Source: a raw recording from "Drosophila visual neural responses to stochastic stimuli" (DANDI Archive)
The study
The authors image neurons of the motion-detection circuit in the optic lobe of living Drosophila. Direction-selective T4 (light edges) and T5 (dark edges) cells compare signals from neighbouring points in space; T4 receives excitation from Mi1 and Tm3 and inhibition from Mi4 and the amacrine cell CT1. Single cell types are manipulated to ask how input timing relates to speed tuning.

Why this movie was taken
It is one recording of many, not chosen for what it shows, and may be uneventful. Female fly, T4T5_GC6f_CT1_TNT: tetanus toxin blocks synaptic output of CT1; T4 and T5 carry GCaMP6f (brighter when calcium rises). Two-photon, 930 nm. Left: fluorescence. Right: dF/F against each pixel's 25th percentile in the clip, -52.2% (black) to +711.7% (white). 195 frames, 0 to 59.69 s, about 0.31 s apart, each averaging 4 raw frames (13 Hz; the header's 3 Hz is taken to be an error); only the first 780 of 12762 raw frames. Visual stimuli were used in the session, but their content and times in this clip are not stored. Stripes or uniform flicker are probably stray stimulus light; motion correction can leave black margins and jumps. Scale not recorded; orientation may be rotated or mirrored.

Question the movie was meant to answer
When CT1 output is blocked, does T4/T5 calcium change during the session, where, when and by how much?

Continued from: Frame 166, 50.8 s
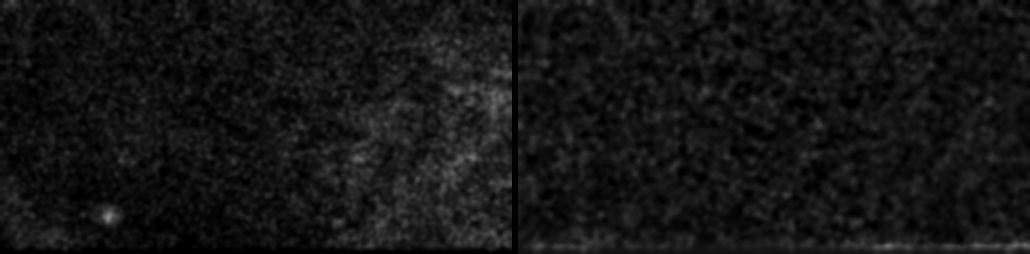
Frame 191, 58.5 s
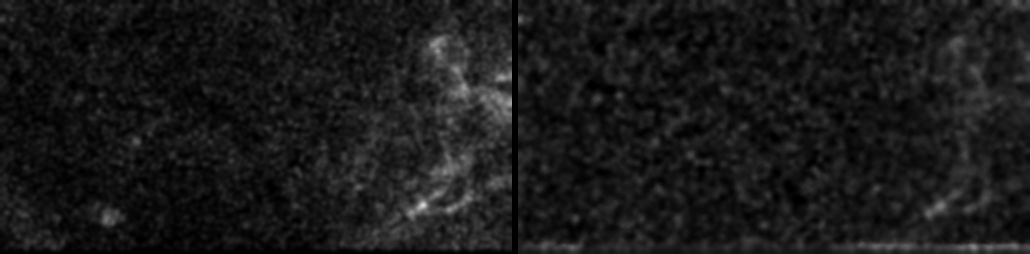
The T4/T5 population stays near rest until at least 57.2 s, then calcium appears to rise across the banded neuropil itself. By 58.5 s a network of fine, branching neurites stands out along much of the bands in GCaMP6f, with a modest dF/F rise, perhaps 100 to 200%, strongest at one swelling near its end. These are probably axons or dendritic branches of several cells, the swelling perhaps a bouton or branch point.

Unlike the three bouts, which filled compact clusters beside the bands to several hundred percent, this rise is weak and spread along thin processes, while the strip beside them stays quiet. It may be the start of another response, or broad, weak drive to these cells. The isolated spot keeps its place but looks broader, so sideways drift is unlikely, whereas refocusing could bring resting neurites into view and mimic part of the rise. The long quiet before it again shows no sustained activity without CT1 output.

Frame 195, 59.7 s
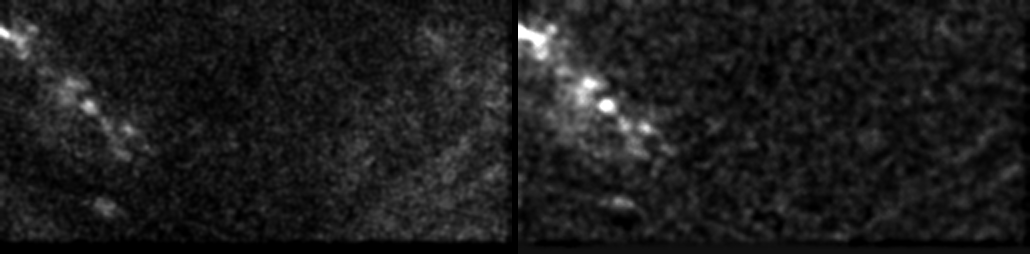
A fifth bout of calcium entry is under way in the T4/T5 neuropil as the clip ends, starting at the field edge opposite the bands, where the first bout's second group rose. A process there is faintly raised at 58.8 s, fills by 59.1 s and is far above the top of the dF/F scale by 59.4 s, when a thin, weaker extension reaches inward. By 59.7 s a chain of swellings farther along the same diagonal strip is several hundred percent up, some saturated, within a diffuse haze. These are probably boutons or fine branches of several cells.

The spread toward the bands, on the same row as the first bout, suits an edge crossing neighbouring receptive fields in that direction. Here, though, the edge group stays bright as the chain fills. The isolated spot's paired bright and dark sides show tissue movement at 59.7 s, so refocusing may exaggerate the last step.

The banded network peaks from 58.5 to 58.8 s and fades by 59.4 s as the strip takes over. The first bout ran in the same order, bands and nearby boutons first and the opposite edge about a second later, so the rise at 58.5 s was probably a weak opening phase of this response, not just refocusing. CT1's contribution remains untested without stimulus times and a matched control.

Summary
T4 and T5 cells combine excitation and inhibition from neighbouring points in space to detect moving edges. Here tetanus toxin should silence CT1's GABA release, and GCaMP6f reports T4/T5 calcium. The population spent most of the minute near rest, broken by five ordered sweeps in which compact groups of processes, probably boutons, axon terminals or fine dendritic branches, filled with calcium one after another.

The first sweep (10.2 to 13.2 s, after a separate group at 9.2 to 10.5 s) ran along a diagonal strip toward the oblique bands. The second (23.4 to 25.2 s) moved the same way. The third (33.5 to 36.3 s) ran away from the bands, across the whole strip. A fourth, weak one (46.5 to 48.0 s) followed the third's direction. The fifth (58.8 s to the end) began like the first. Sweeps one to three crossed the same stretch in about 1.3 to 1.6 s, and most groups cleared within about a second. Five other flies of the dataset, a genetic control among them, show activity at matching clip times (weakest match in one), so the drive is very probably a shared visual stimulus, not spontaneous.

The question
Partly answered. T4/T5 calcium does change with CT1 output blocked, mainly in the diagonal strip, at 9.2 to 13.5 s, 23.4 to 25.2 s, 33.5 to 36.3 s, weakly at 46.5 to 48.0 s, and from 57.8 s. Peaks reach several hundred percent in all but the weak sweep (about 80%), some above the 711.7% display limit. Near-rest frames such as 7.7 and 30.5 s show the contrast. Percentages are approximate because resting signal is faint, and tissue shifts, notably near 11.4 s, distort some steps. The control fly responds at about the times of the first and third sweeps too, but from another plane and baseline, so the clip cannot show whether CT1 loss altered response size, timing or direction tuning. Activity does return to rest without CT1 output.

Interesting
1. Opposite sweep directions used neighbouring rows of the strip: sweeps one, two and five one row, three and four the other, with roughly two to three times more signal on the preferred row in one and three. Lobula plate layers would give this, so direction selectivity may largely survive without CT1. I am fairly sure of the two rows, unsure of the anatomy. Test: known moving edges in both directions, with a layer marker, with and without toxin.

2. The diffuse background rose with sweeps one and three and fell with two and four, by a similar amount in bright and dim tissue, in all six flies to varying degrees. This is probably stray screen light, so bright edges probably drove the strong sweeps and dark edges the weaker ones. The weaker ones may reflect fewer T5 than T4 processes in this plane. Confidence is moderate. Test: the stored stimulus record, or T4-only and T5-only GCaMP.

3. The oblique bands rose before the strip in sweeps one, three and five (9.2, 33.5, 57.8 s), and briefly at 0.3 s, and the far-corner neuropil peaked as the front crossed mid-field (12.0, 23.7, 35.1 s). The bands may respond to stimulus onset, and the corner may be another layer mapping the same place. Confidence is low to moderate. Test: a wider volume with receptive-field mapping.

